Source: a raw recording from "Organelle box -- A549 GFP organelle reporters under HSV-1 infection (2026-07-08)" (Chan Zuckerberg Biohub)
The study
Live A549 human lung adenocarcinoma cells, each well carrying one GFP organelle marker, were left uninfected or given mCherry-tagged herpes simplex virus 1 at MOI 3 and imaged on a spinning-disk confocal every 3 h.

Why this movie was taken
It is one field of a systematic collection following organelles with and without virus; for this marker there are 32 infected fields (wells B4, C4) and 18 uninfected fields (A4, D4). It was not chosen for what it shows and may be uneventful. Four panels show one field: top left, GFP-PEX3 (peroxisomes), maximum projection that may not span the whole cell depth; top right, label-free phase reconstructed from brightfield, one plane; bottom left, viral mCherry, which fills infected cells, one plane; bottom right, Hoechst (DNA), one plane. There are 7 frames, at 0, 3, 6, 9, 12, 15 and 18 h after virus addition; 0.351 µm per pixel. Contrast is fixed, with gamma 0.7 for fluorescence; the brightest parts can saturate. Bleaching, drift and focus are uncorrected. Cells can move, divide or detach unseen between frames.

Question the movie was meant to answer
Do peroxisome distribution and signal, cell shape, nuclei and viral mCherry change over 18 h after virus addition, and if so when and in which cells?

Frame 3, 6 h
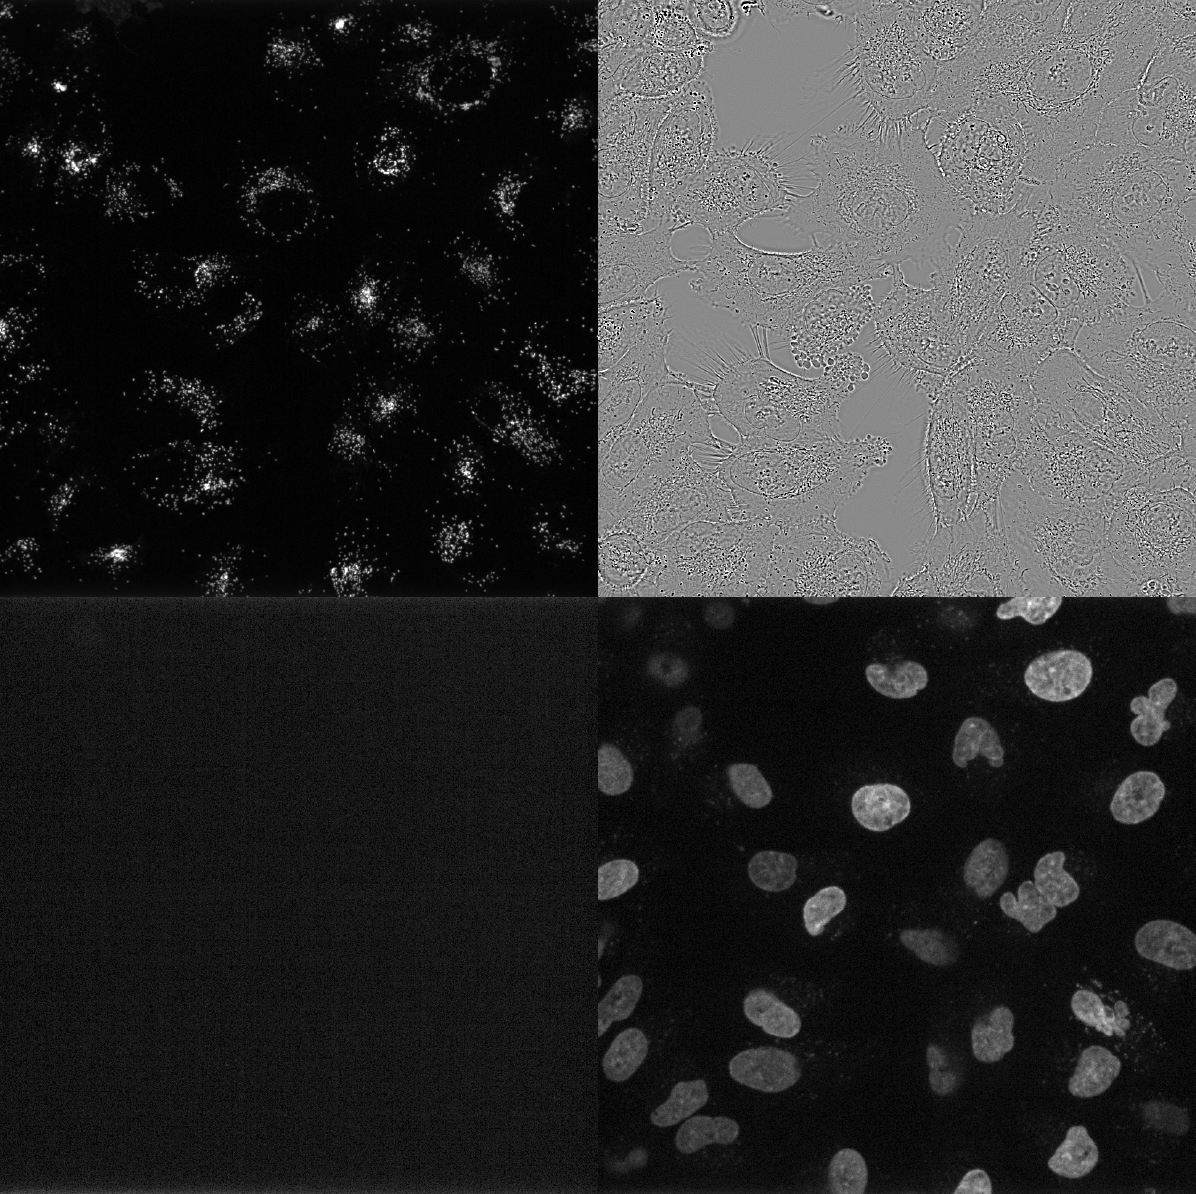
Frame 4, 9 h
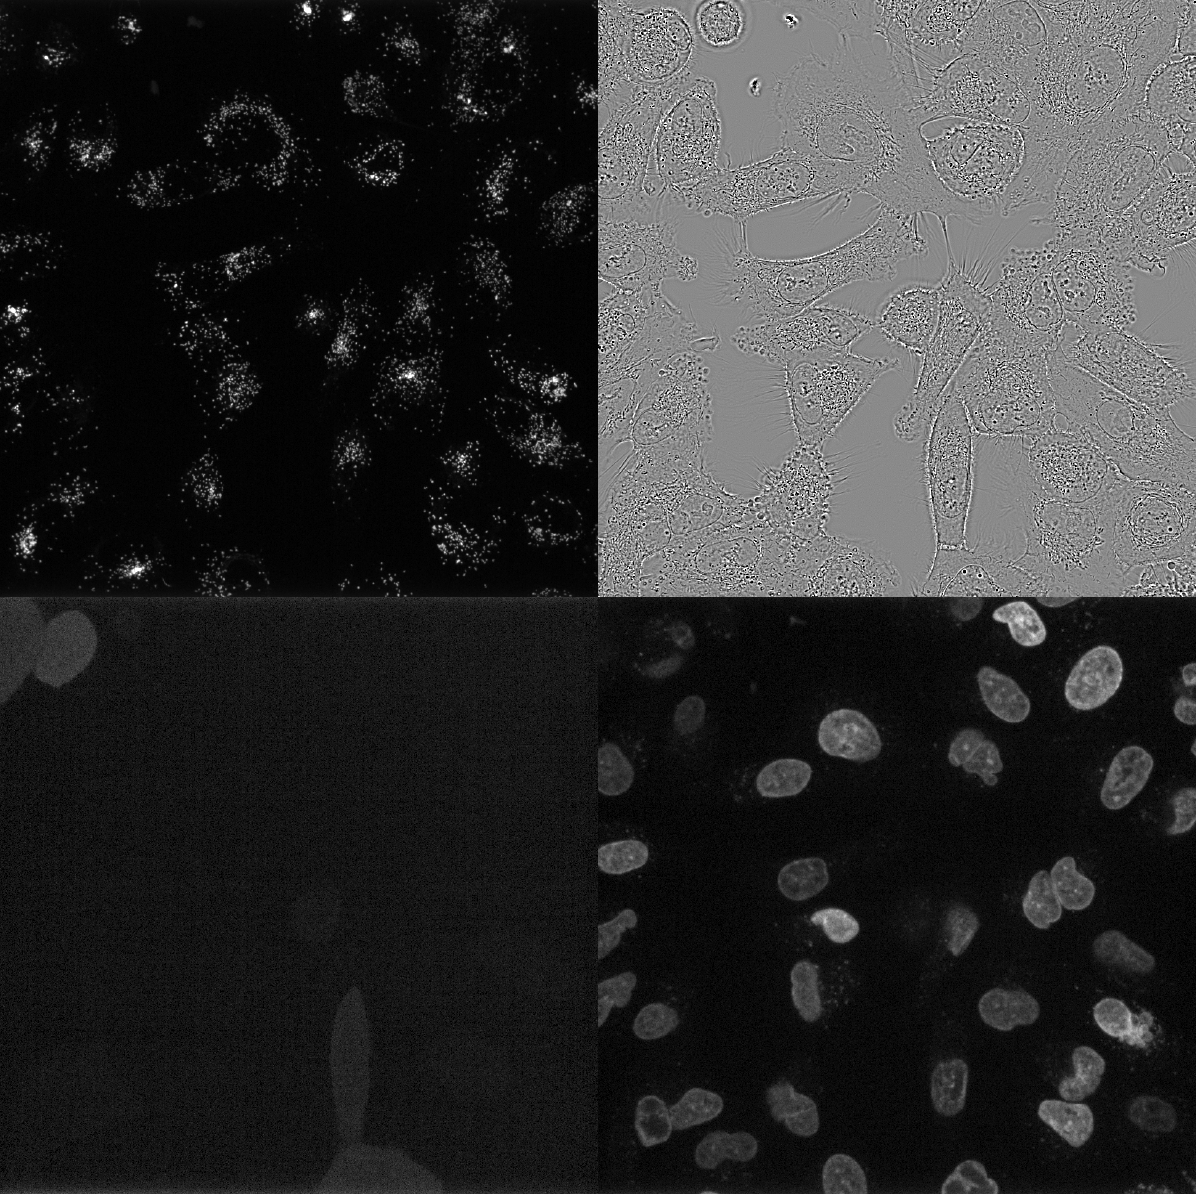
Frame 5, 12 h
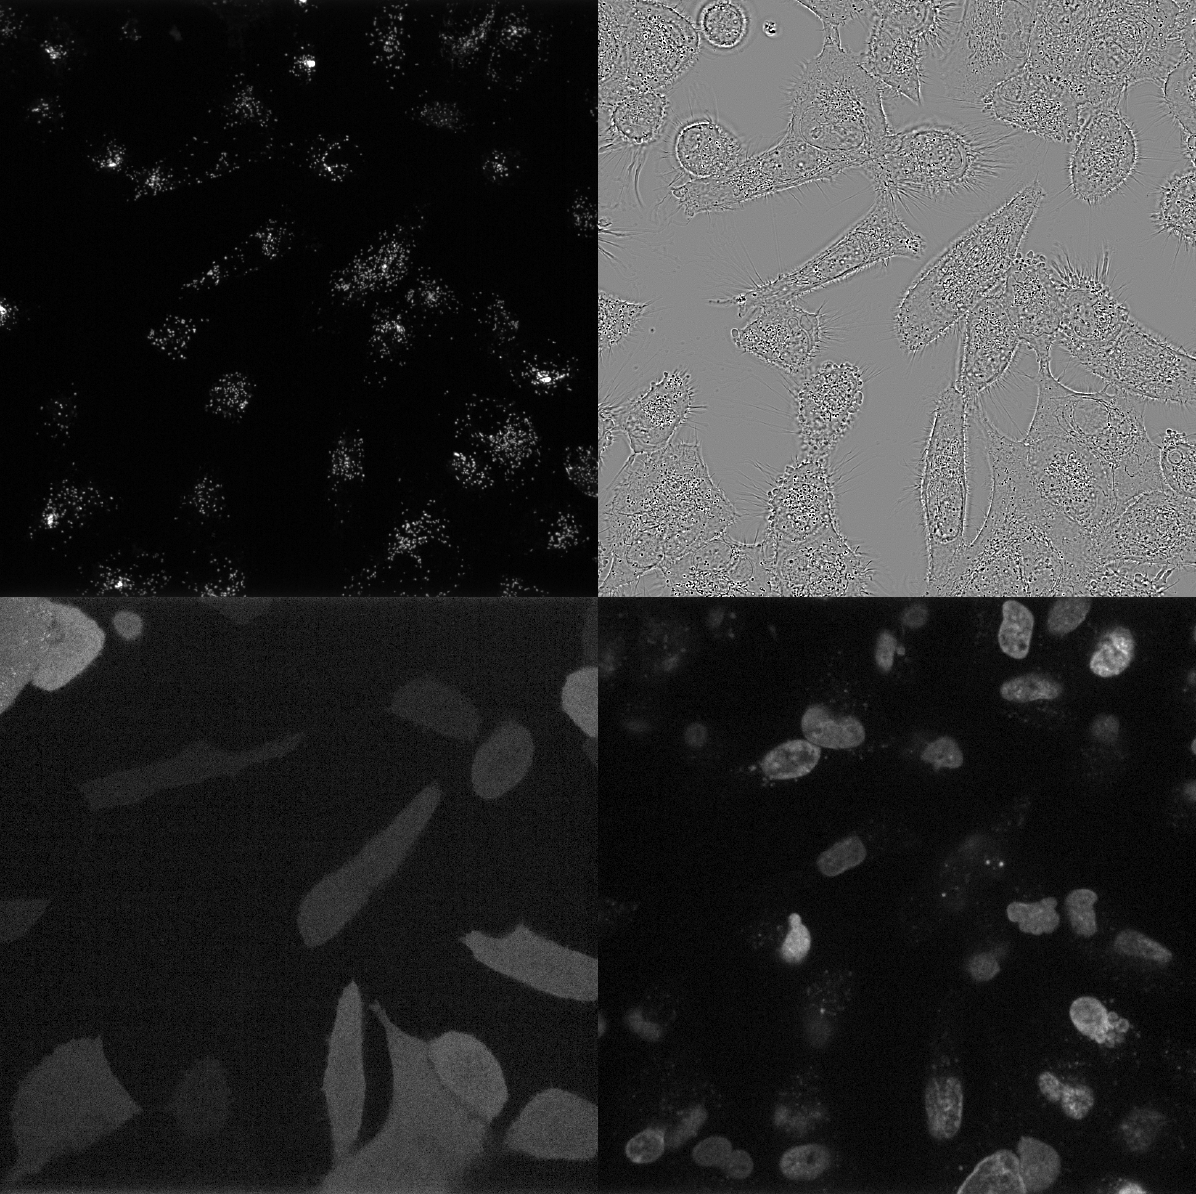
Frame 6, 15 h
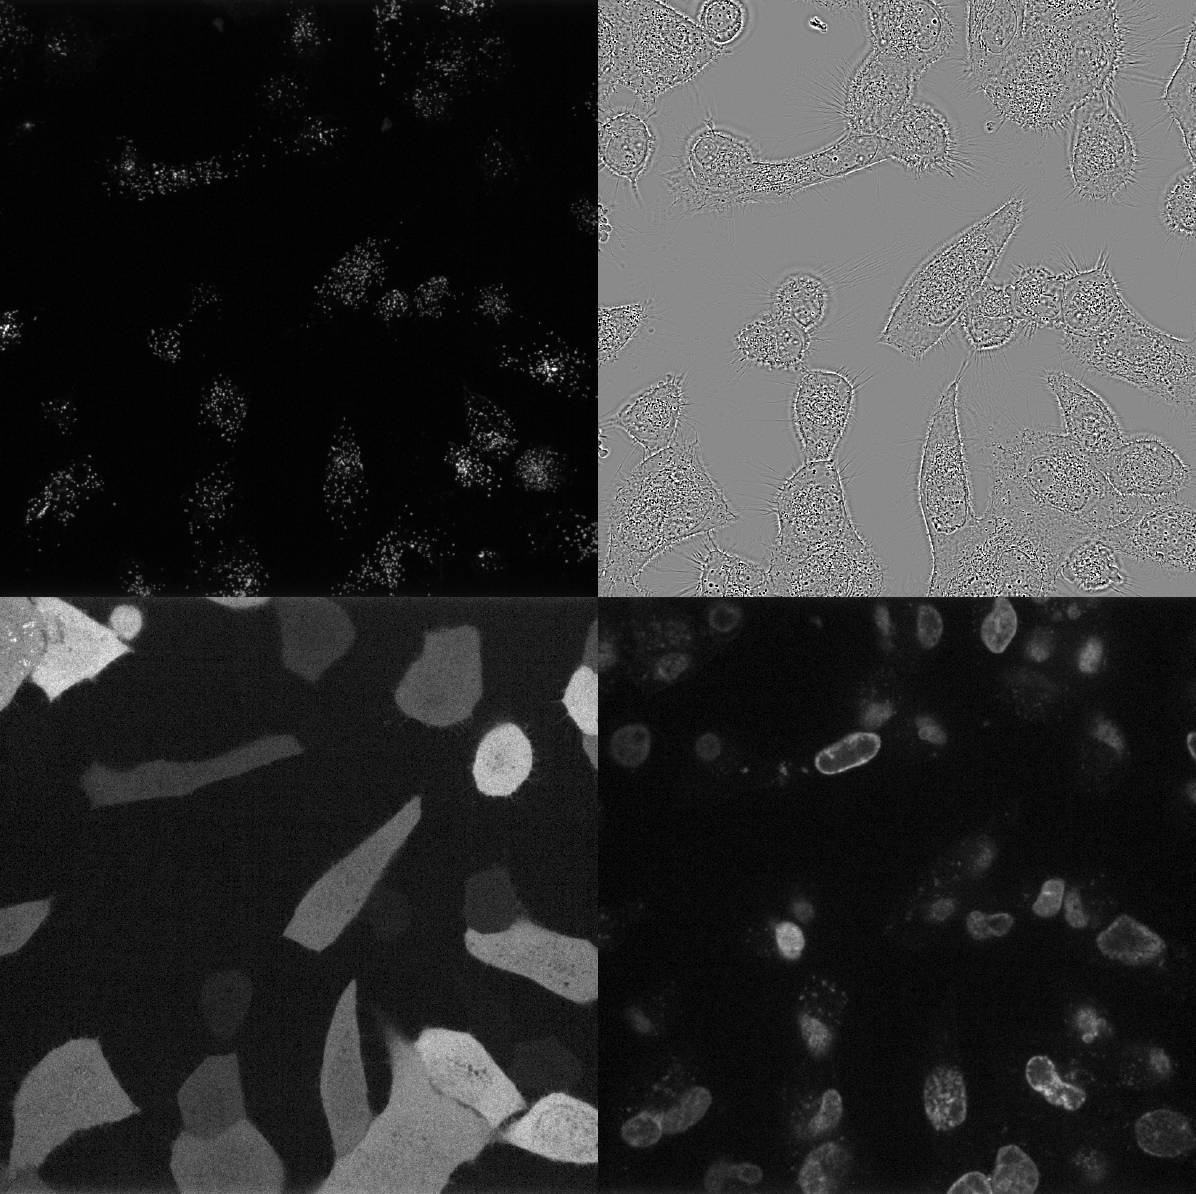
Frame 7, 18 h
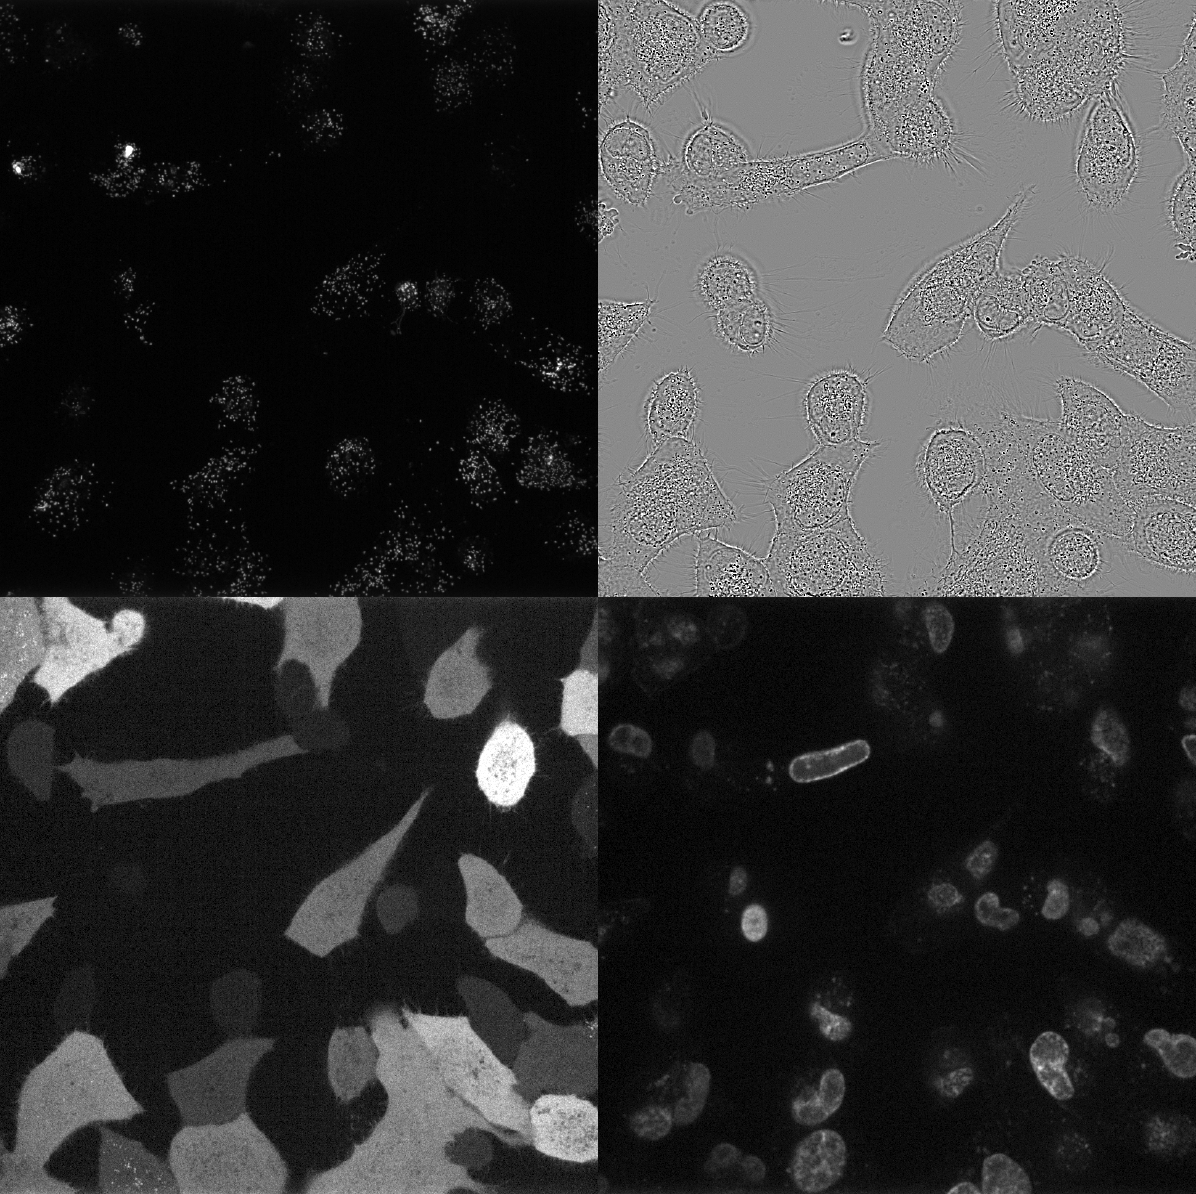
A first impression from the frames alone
The cells that accumulate the most viral mCherry lose almost all GFP-PEX3, while other bright cells keep their puncta. Seen: the oval cell goes from dim to near-saturated mCherry between 12 and 18 h as its peroxisome puncta nearly vanish (about 95% by the earlier measurement; about 90% in the corner cell). Across the other cells GFP does not follow mCherry. Known: other work reports that HSV-1 increases peroxisome biogenesis, so a near-complete loss is in the opposite direction. Inference: it looks like a threshold or late-stage event, such as host shutoff stopping PEX3 resupply, pexophagy, or PEX3 leaving peroxisomes, and not a graded dose response. Rounding out of the projected depth could mimic it.

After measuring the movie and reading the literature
Some virus-bright cells lose their peroxisome signal
Among ten herpes-infected cells brightest in viral protein, six had very little peroxisome marker at 18 h but only three were seen losing it and four kept plenty, so high viral protein may mark cells at risk but is not a switch.

The named oval cell is real. Within its mCherry outline GFP falls 75% between 12 and 18 h and spots fall from 18 to 4, as mCherry rises about ninefold. But most of its loss seems to come earlier: fixed circles on the likely predecessor hold near 150k to 9 h and drop to 42k at 12 h, when mCherry is barely visible. That link is inferred from position and neighbours. The corner cell loses about 70%, not 90%.

Does high mCherry go with loss? Four fields contain ten objects above mCherry 600 at 18 h. Six are GFP-poor, against 3 of 87 dimmer infected objects, so the first reader's association has some support. It is weaker than it looks. The cut was chosen afterwards; without the main field it is 2 of 6 against 3 of 70 (p=0.047); three of the six poor objects touch the frame and two are small. Only three of the ten were seen to lose 70% or more over 12-18 h; two were already poor and one could not be tracked. Four of ten keep 30-158 puncta, which rules out a strict switch. There is no graded relation outside the main field (rho -0.08, -0.08, +0.03), and 25 tracked cells have a median GFP ratio of 1.01.

A broader trend is steadier: 4 of 4 infected fields lose 53-62% of total GFP by 18 h, and 0 of 2 uninfected fields do. Between 9 and 12 h this fall is at least as strong where mCherry is not yet visible, which also speaks against mCherry level as the trigger.

The maximum projection could produce part of this: retracting cells stack puncta or lift them out of range. Blur alone could not, since it conserves summed light, and the remaining puncta are dim but sharp. Loss beyond the projected depth is not excluded. Host shutoff without PEX3-GFP resupply is the main biological rival; pexophagy and escape to the cytosol have no support here. None of these mechanisms was tested, and GFP loss is not shown to be peroxisome loss.

No paper accompanies the record. The nearest opened paper, PMC9366835, states that HSV-1 raises peroxisome number. What remains new is a possible near-total PEX3-GFP loss in a minority of infected cells, which full 3D sums with an endogenous peroxisome stain across all 32 infected fields would test.

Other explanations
1. Retraction or rounding reducing projected GFP: about 40% as main cause. For: coincides with retraction at 9-12 h and nuclei leaving the Hoechst plane. Against as the whole story: the oval cell's area rises from 3368 to 5439 px while GFP falls; remaining puncta are sharp; interior GFP density does not depend on area (rho 0.08).

2. Host shutoff without resupply: about 35%. For: decline in 4 of 4 infected and 0 of 2 uninfected fields. Against: 25 tracked positive cells have a median ratio of 1.01; and from 9 to 12 h GFP fell more in zones without visible mCherry (-31 to -49%) than in positive zones (-22% to +6%). Zones mix moving cells, and negative cells may be infected at an earlier stage.

3. Chance, edge truncation and small fragments creating the bright-tail enrichment: about 30% for the enrichment specifically. Of 6 poor bright objects, 3 touch the frame edge and 2 are under 1200 px.

4. Pexophagy: about 8%, no direct test. NBR1, a pexophagy receptor by general knowledge, is among adaptors an HSV-1 preprint studies as lost.

5. PEX3-GFP released to cytosol or ER: about 4%. Diffuse GFP flat at 3.64, with coarse 8-bit sensitivity.

6. Lysis or death: about 5%; the oval cell keeps and raises mCherry.

7. Bleaching: about 2% for totals. Controls hold their totals, though their spot peaks dim 19-27% (infected 33-36%).

8. Mislinked oval cell at 9-12 h: about 10%; would remove the timing argument, not the 12-18 h loss.

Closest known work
Nearest opened: PMC9366835 (by keyword) states that HSV-1 increases peroxisome biogenesis and that the group earlier showed peroxisome numbers rise; its detailed peroxisome imaging is of HCMV with PEX14 antibody. Same: HSV-1 and peroxisomes. Differs: opposite direction, no PEX3-GFP single-cell time course. The original study it cites was not retrieved. Left as new: PEX3-GFP falling in infected A549 fields, near-absent in a few cells.

PMC7539533 (opened by keyword): 496 host proteins down >2-fold, most changes late, linked to host shutoff; passages returned did not mention PEX3, tables not seen.
PMC7273502 (opened by keyword): HSV-1/VZV proteomes; one peroxisome-fission enrichment entry; no PEX3 loss in passages returned.
PMC7925104 (opened by keyword): host RNA loss; no peroxisome data in passages returned.
PMC5320731 (opened by keyword): VP16 dampens peroxisomal MAVS signalling; no peroxisome loss in passages returned.
PMC13585023 (opened by keyword): HSV-1 loss of mitophagy adaptors; mitochondria.
PMC7064786 (HIV-1) and PMC6678468 (Zika), not opened: abstracts report peroxisome depletion.
PMC5671993, not opened: HSV-1 gene-expression onset varies >3 h between cells.

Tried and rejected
Deterministic threshold and graded dose: rejected. Tail enrichment: found on rechecking; my first summary, using interior cells over 1500 px, missed it. Bleaching as sole cause: rejected. Pure blur: summed signal would be conserved, but fell. Release to cytosol: no rise. 15-18 h tracking: no relation (rho 0.09, n=53). Uninfected nucleus-centred zones are not comparable over time because nuclei leave the plane and control density changes; they also include a few low zones at 18 h (3 of 33 below 10k in A4_8, 0 of 32 in D4_3), which is against low GFP being infection-specific. Automatic masks merge or split touching cells. All 3 listed infected movies and 2 of 6 listed uninfected movies were opened.

